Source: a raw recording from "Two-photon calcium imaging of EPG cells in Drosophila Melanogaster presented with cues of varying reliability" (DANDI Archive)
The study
The authors image EPG neurons, the head-direction (compass) cells of the Drosophila central complex, in head-fixed flies walking on an air-supported ball. They ask how the reliability of visual and wind cues shapes the head-direction signal, and how cues are combined and learned.

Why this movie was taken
It is one of many recordings, from an adult female (fly 63, 60D05/GCaMP7f) shown a bright stripe rotating in open loop, independent of her turns. Stripe speed, direction and position are not in the file. Two-photon imaging of the protocerebral bridge, which runs across the frame; each half maps the full circle of directions. GCaMP7f brightens with calcium, a proxy for activity. Top: fluorescence, mean of 12 planes. Bottom: rise above each pixel's 20th percentile, more smoothed; leftover brain movement also shows there. 138 frames, 0 to 29.88 s, about 0.22 s apart, each averaging two volumes. Rotated 90 degrees, possibly mirrored; rigid in-plane motion correction; bleaching uncorrected; fixed contrast; scale not recorded. Plane averaging removes depth. The ball heading (not shown in the frames) changed by about 180 degrees in the first 3 s, then by smaller turns both ways.

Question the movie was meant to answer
How is EPG activity distributed along the bridge while the stripe rotates, and does it change over time?

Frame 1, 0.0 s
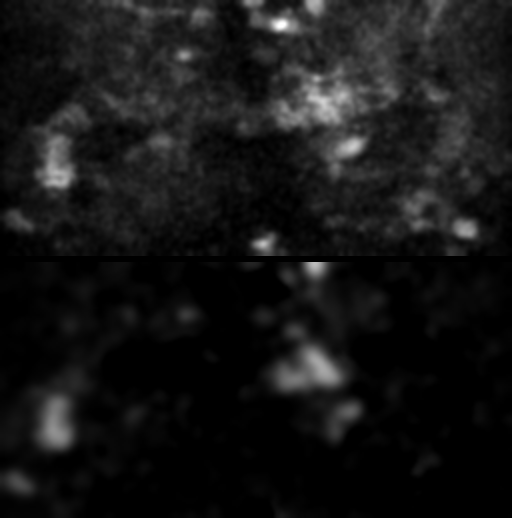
EPG neurons are the fly's compass cells. From other work, each has dendrites in one wedge of the ellipsoid body and sends its axon to one glomerulus of the protocerebral bridge. Recurrent excitation through partner cells and broad inhibition, partly from Delta7 neurons in the bridge, restrict activity to a single "bump" of neighbouring EPG cells. Turning signals push the bump around, while ring neurons carrying visual input can anchor it to a landmark. Because each half of the bridge maps the full circle, one heading should produce two matched bumps. Here the stripe rotates regardless of the fly's turns, so vision and self-motion can disagree, which tests which signal the compass follows.

At this moment the network appears to hold one direction. GCaMP7f is raised at the outer end of one half of the bridge and near the midline in the other, while most glomeruli between and beyond them stay dim. That spacing fits two copies of a single bump, roughly one map cycle apart. Compact bright spots away from the bridge arch are probably cell bodies or neurites, and some of their apparent rise could be brain movement. One frame cannot show whether the bump is moving or what drives it.

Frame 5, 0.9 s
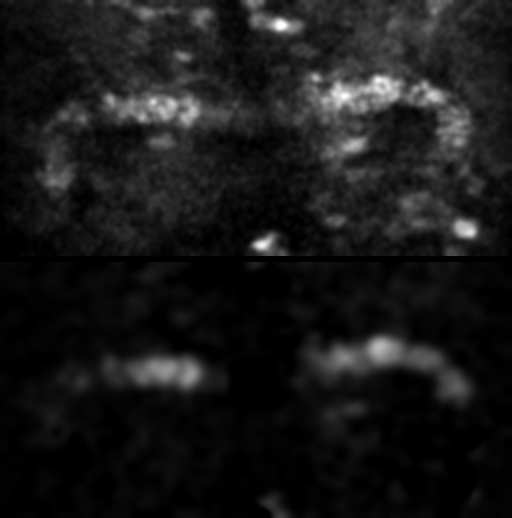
The compass signal is changing direction. In one half of the bridge, EPG activity leaves the outermost glomeruli and builds up in glomeruli closer to the midline; in the other, it extends from near the midline toward the outer end. Both copies therefore travel the same way along the bridge, as expected if a single heading estimate is rotating. The other off-arch spots raised at 0.0 s fade almost at once, so those were probably brain movement or the microscope settling.

The shift is underway by 0.4 s and covers roughly a third of the circle by 0.9 s. The bend of the first half stays dim, but measured against their own range its glomeruli light up in order, so the bump probably slides through it and weak labelling hides the passage. No activity appears at the opposite ends of the halves, so this is not a wraparound. Slow GCaMP7f decay and volume averaging probably widen the active zone, which is broad by 0.9 s. Inhibition presumably silences the EPG cells left behind as recurrent excitation recruits their neighbours.

The ball turned about 119 degrees in this first second, close to the bump's own shift, so self-motion drive is plausible. The rotating stripe could also be pulling the bump.

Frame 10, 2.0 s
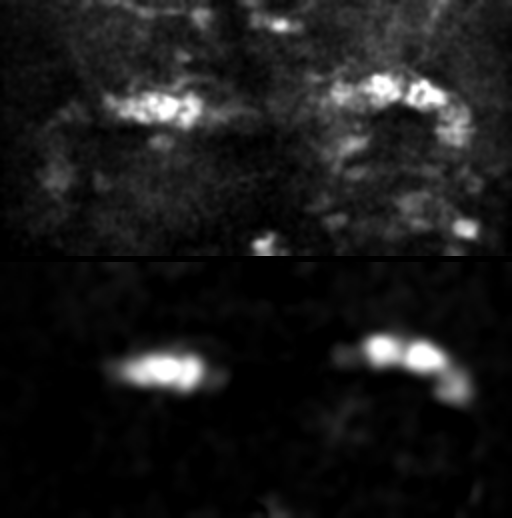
The compass network settles on a new direction and strengthens there. Until about 1.3 s the bump keeps travelling the way it was going: EPG activity near the midline in one half fades while glomeruli farther out and around the bend brighten, and in the other half the active zone spreads slightly toward the midline. Travel then nearly stops, about half the circle from the start, but GCaMP7f keeps rising in the core glomeruli of both copies. From about 1.5 s the leading edges weaken and, by 2.0 s, a faint signal returns on the trailing side in one half, a hint of a small backward drift.

The broad zone at 0.9 s has thus resolved into two compact bumps, as expected when recurrent excitation reinforces the winners and inhibition suppresses the rest. The rise probably combines stronger firing with calcium building up in cells that now stay active. In other work bump amplitude also grows with turning speed (PMC5440168), but the ball turned only about 50 degrees between 1 and 2 s, less than half as far as in the first second, so faster turning is a poor explanation here. Stronger visual input remains possible.

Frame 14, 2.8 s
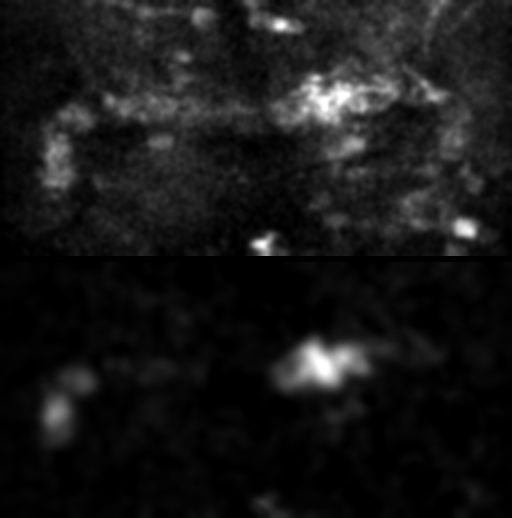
The compass reverses: the fainter backward signal at 2.0 s was the start of a swing back toward the direction held at the outset. EPG activity in one half of the bridge leaves the bend and builds near the midline; in the other, it fades from the middle glomeruli while the bend and outer end light up. The two copies again travel together, supporting a single shared bump.

Most of the shift happens by 2.4 s, when old and new glomeruli glow together; afterwards the old sites mainly fade. That tail probably mixes inhibition with slow GCaMP7f decay. The outer copy stays weaker, perhaps because of depth, expression or input differences.

The swing back covers about a third of the circle between 2.0 and 2.8 s, yet the ball turned only about 14 degrees from 2 to 3 s and continued the same way. Self-motion can therefore fit the outward swing but not the return. Pull from the stripe is the more plausible cause of the reversal, although its position is unknown.

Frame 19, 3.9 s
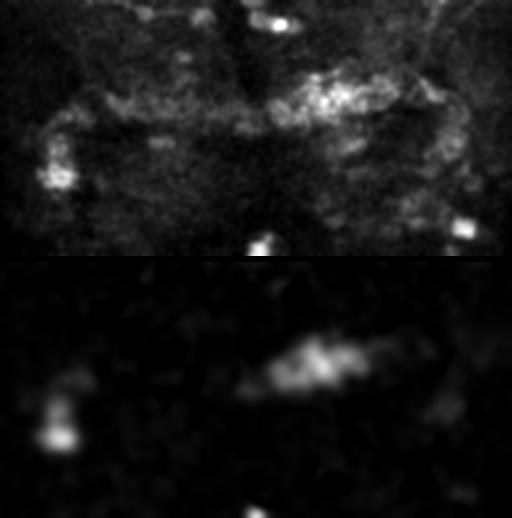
The compass finishes its swing back, then mostly holds a direction close to the one it had at the start. In one half of the bridge, EPG activity moves past the bend to the outermost glomeruli, where GCaMP7f climbs until about 3.5 s and then levels off while the glomeruli just behind it dim. The other copy shifts only slightly toward the midline and loses some of its peak. This drift is smaller and slower than the reversal before it.

From about 3.5 s a weak signal grows just across the midline, and by 3.9 s there is a fainter one in the opposite outer limb. In a circular map, activity leaving one end of a half should reappear at its other end, so these are probably the bump's edge wrapping around, though the second is barely above flicker.

The outer copy now rivals its partner, so its earlier weakness was probably partly transitional or specific to those glomeruli, not a lasting imbalance between halves. The ball turned back only about 24 degrees between 3 and 4 s, too little to mark self-motion as the driver; without stripe position the cause stays unresolved.

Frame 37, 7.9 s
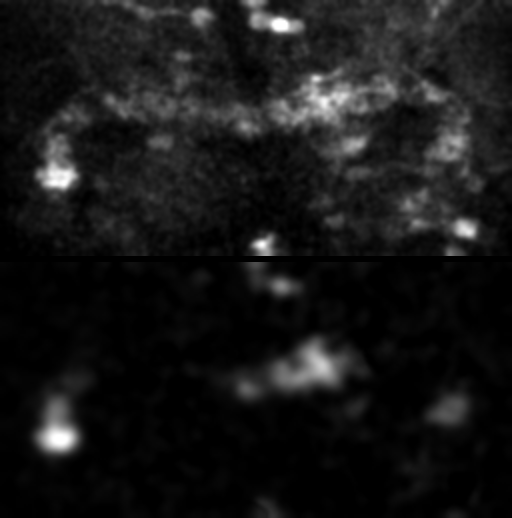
The compass probably completes a full rotation, returning by 7.9 s to nearly its 3.9 s direction. By 4.6 s the old bumps give way to a dim, broad pattern. EPG activity then appears in the middle of one half while its bend stays dim, and in the opposite outer limb, already faintly active at 3.9 s. Both copies sharpen and brighten by 5.9 s, then travel the same way: one past the bend to its outermost glomeruli, the other from limb and bend toward the midline. At 7.9 s activity returns just across the midline and in the opposite limb, supporting wraparound.

This travel continues the direction of the swing back after 2.0 s and is opposite to the first outward swing. The crossing at 4.6 s is the uncertain step: glomeruli on both sides of the old bump glow before the new ones win, so a wrap forward is likely but a brief backward jump remains possible.

A turn of roughly 4 s, while the ball heading stayed within about 35 degrees, favours visual drive from the stripe. The dim phase may reflect weaker input or handover between cell groups.

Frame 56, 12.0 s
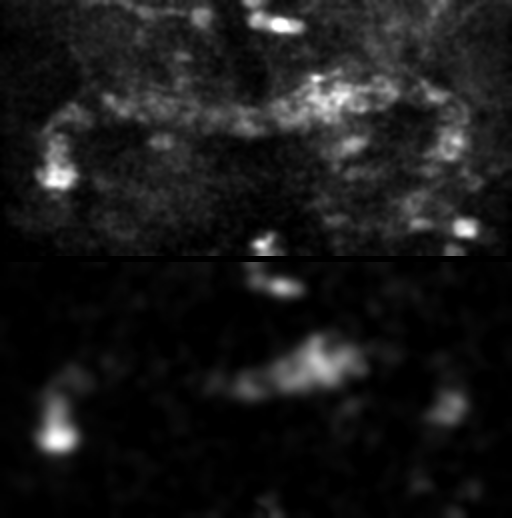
The compass completes another turn, returning to its 7.9 s direction about 4.1 s later, much as it did after 3.9 s. EPG activity spreads dimly along the bridge at 8.5 s, then condenses by 9.2 s into the middle of one half and the opposite bend and outer limb. Both copies then travel together, one to its outermost glomeruli, the other toward the midline. They creep until about 9.8 s, cross roughly a third of the circle within 0.5 s, then creep again from 10.5 s as the wraparound signals return by 12.0 s.

This near-regular repeat strengthens the case for stripe drive, although stripe timing is unavailable. Dimming again at the same phase suggests a recurring cause, perhaps weaker visual input at certain stripe positions or a rapid handover blurred by averaging, rather than random loss of the bump.

One off-arch spot brightens and fades with the cycle: it may be a direction-tuned EPG cell body or neurite, though rhythmic brain movement remains possible.

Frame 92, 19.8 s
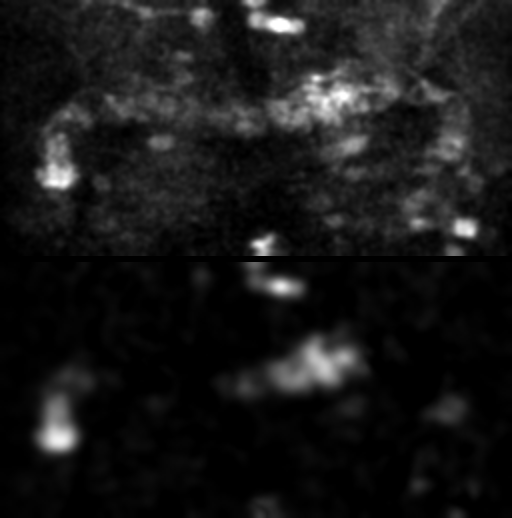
The compass keeps circling without a visible change in its basic pattern. At 19.8 s it again holds roughly the direction of 12.0 s, with EPG activity in the outermost glomeruli of one half and beside the midline in the other. The latest turn took about 4 s, fitting two turns since 12.0 s and supporting, without proving, stripe drive.

The turn is uneven. Activity dims and spreads at 16.4 s, peaks by 17.4 s, crosses to the next glomeruli by 18.3 s, then nearly stalls from 18.8 s. As the bump re-forms, the outer limb leads the bend, favouring forward wraparound over a backward jump, though 15.9 s hints at slight backward drift first. Uneven visual input or mapping, or self-motion signals, could vary its speed.

The off-arch spot again brightens with the outermost glomeruli and fades as they fall silent, so a direction-tuned EPG cell body or neurite looks more likely. Wraparound is weaker than at 12.0 s; this small difference does not show learning.

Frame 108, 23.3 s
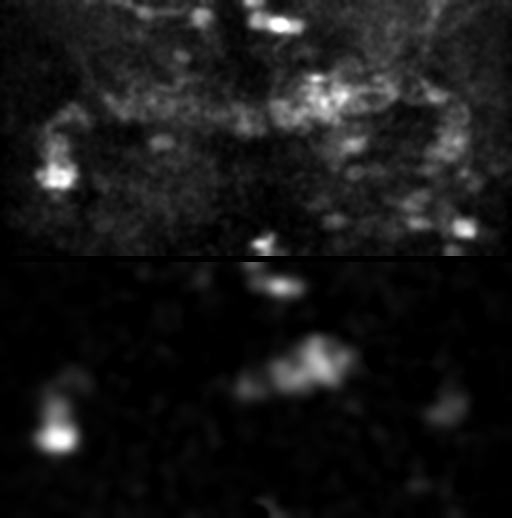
The compass completes another turn in the same direction, so by 23.3 s EPG activity again occupies the outermost glomeruli of one half and those beside the midline in the other, nearly as at 19.8 s. The turn takes about 3.5 s, against roughly 4 s before, but the bump lingers at this direction, so a real speed-up is uncertain.

The handover is brief this time. Activity dips around 20.1 to 20.3 s, less than at 16.4 s, and by 20.5 s both copies have re-formed, in the middle of one half and in the opposite limb and bend. Both then creep by similar amounts until about 21.4 s and cross together by 22.2 s, one rounding its bend visibly and the other reaching its outer limb. That partner's bend is dim, but measured against their own range its glomeruli light up in order, so this is probably rapid travel through weakly labelled glomeruli that only looks like a jump.

The off-arch spot fades and recovers slightly after the outermost glomeruli, as expected if calcium in an EPG cell body lags its axon, though slightly different tuning could also explain it. Bump strength shows no clear lasting change.

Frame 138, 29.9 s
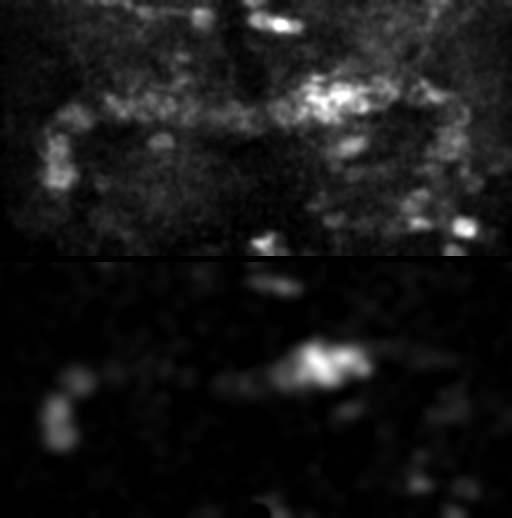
The compass ends the recording still circling the same way. The EPG bump reaches its 23.3 s direction again around 27.0 to 27.5 s, and at 29.9 s it matches 26.0 s, so a turn still takes about 4 s. From 26.0 to 27.5 s it creeps only slightly in both halves, then covers most of the circle in the next 2.4 s. This repeated slow phase favours uneven visual drive or mapping, though stripe timing remains unknown.

The bump dims twice as it leaves the outermost glomeruli, deeply at 24.0 s and more briefly at 27.9 s, when the old glomeruli and their wraparound partners glow dimly together; by 28.4 s the new sites have won. These dips suit a handover within the ring that varies in depth from turn to turn. One copy then rounds its bend continuously, while its partner seems to change limb more abruptly by 29.9 s; its dim bend glomeruli still rise in order, so weak labelling is the likelier reason.

The off-arch spot stays raised after the outermost glomeruli fall silent at 28.4 s, supporting lagging calcium in an EPG cell body or neurite. Bump strength varies within each turn, with no clear trend across the recording.

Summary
EPG neurons form a ring network that holds one heading as a bump of activity: recurrent excitation sustains it, inhibition silences competitors, and visual and self-motion inputs move it (known from other work). Here GCaMP7f shows two matched bumps, one per half of the bridge, travelling together throughout. They first swing about half the circle one way, by 1.3 s, pause, and reverse at about 2 s. From then on they circle the other way to 29.9 s, about seven turns. As each reaches the end of its half, activity reappears at the other end, the wraparound seen weakly at 7.9 and 19.8 s.

Glomeruli near the midline switch on at about 2.3, 6.2, 10.1, 14.0, 17.8, 21.8, 25.6 and 29.6 s, a steady 3.9 s cycle, so the 3.5 s turn was not a real speed-up. The early outward swing coincides with the fly's one large turn, about 119 degrees in the first second and 169 by 2 s. The reversal and the later turns have no matching turn of the ball, so stripe drive probably dominates after the start.

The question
The movie answers it largely. The distribution is clear: EPG activity forms two compact bumps about one map cycle apart (0.0, 2.0, 7.9, 19.8 and 29.9 s). It changes continuously as both circulate, with a dim, broad phase once per turn (for example 4.6, 8.5, 16.4, 24.0 and 27.9 s). After the initial reversal the cycle length shows no lasting change, and bridge fluorescence peaks at the same level in every cycle, though clipped display could hide a small trend. Stripe drive is well supported but not proven without stripe speed and position: in another open-loop recording of this fly the bridge cycles every 1.9 s in the opposite direction, weakly even while the ball is still, and another fly with different turns cycles at about 3.8 s. The recording cannot show learning or the effect of cue reliability.

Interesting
1. The first half-circle was travelled backwards. From 1.3 s the bump already sits where the later 3.9 s cycle would place it, yet it got there by sliding the opposite way, without wraparound, while the fly turned. The stripe may have set the destination and self-motion the route. In a closed-loop wind recording from another fly, turns of this sign move the bump the same way, if the image orientations match. The reversal is clear, the cause uncertain. Test: trigger stripe motion during and between turns in both directions.

2. The compass turns unevenly within a regular cycle. It creeps at two directions and crosses quickly between them, and at one crossing, out of the outermost glomeruli, it dims and spreads, sometimes after a small backward drift. Visual input may map unevenly or weaken where the stripe is hard to see; arenas of a similar kind can leave a gap behind the fly (PMC12724720). Ring attraction may also hand over between sites, while calcium decay and unequal labelling add to the effect. Confidence is moderate. Test: align bump phase to stripe position, reverse and vary stripe speed, and image single volumes in the ellipsoid body.

3. A spot off the bridge follows the outermost glomeruli by about 0.4 s, and its peaks grow across the recording while the bridge stays steady. It may be an EPG cell body or neurite with lagging calcium; a second off-arch spot peaks with the opposite directions, which argues against simple brain movement. The growth could be a slow focus shift. Confidence is low to moderate. Test: add a calcium-insensitive red marker and trace the cell.

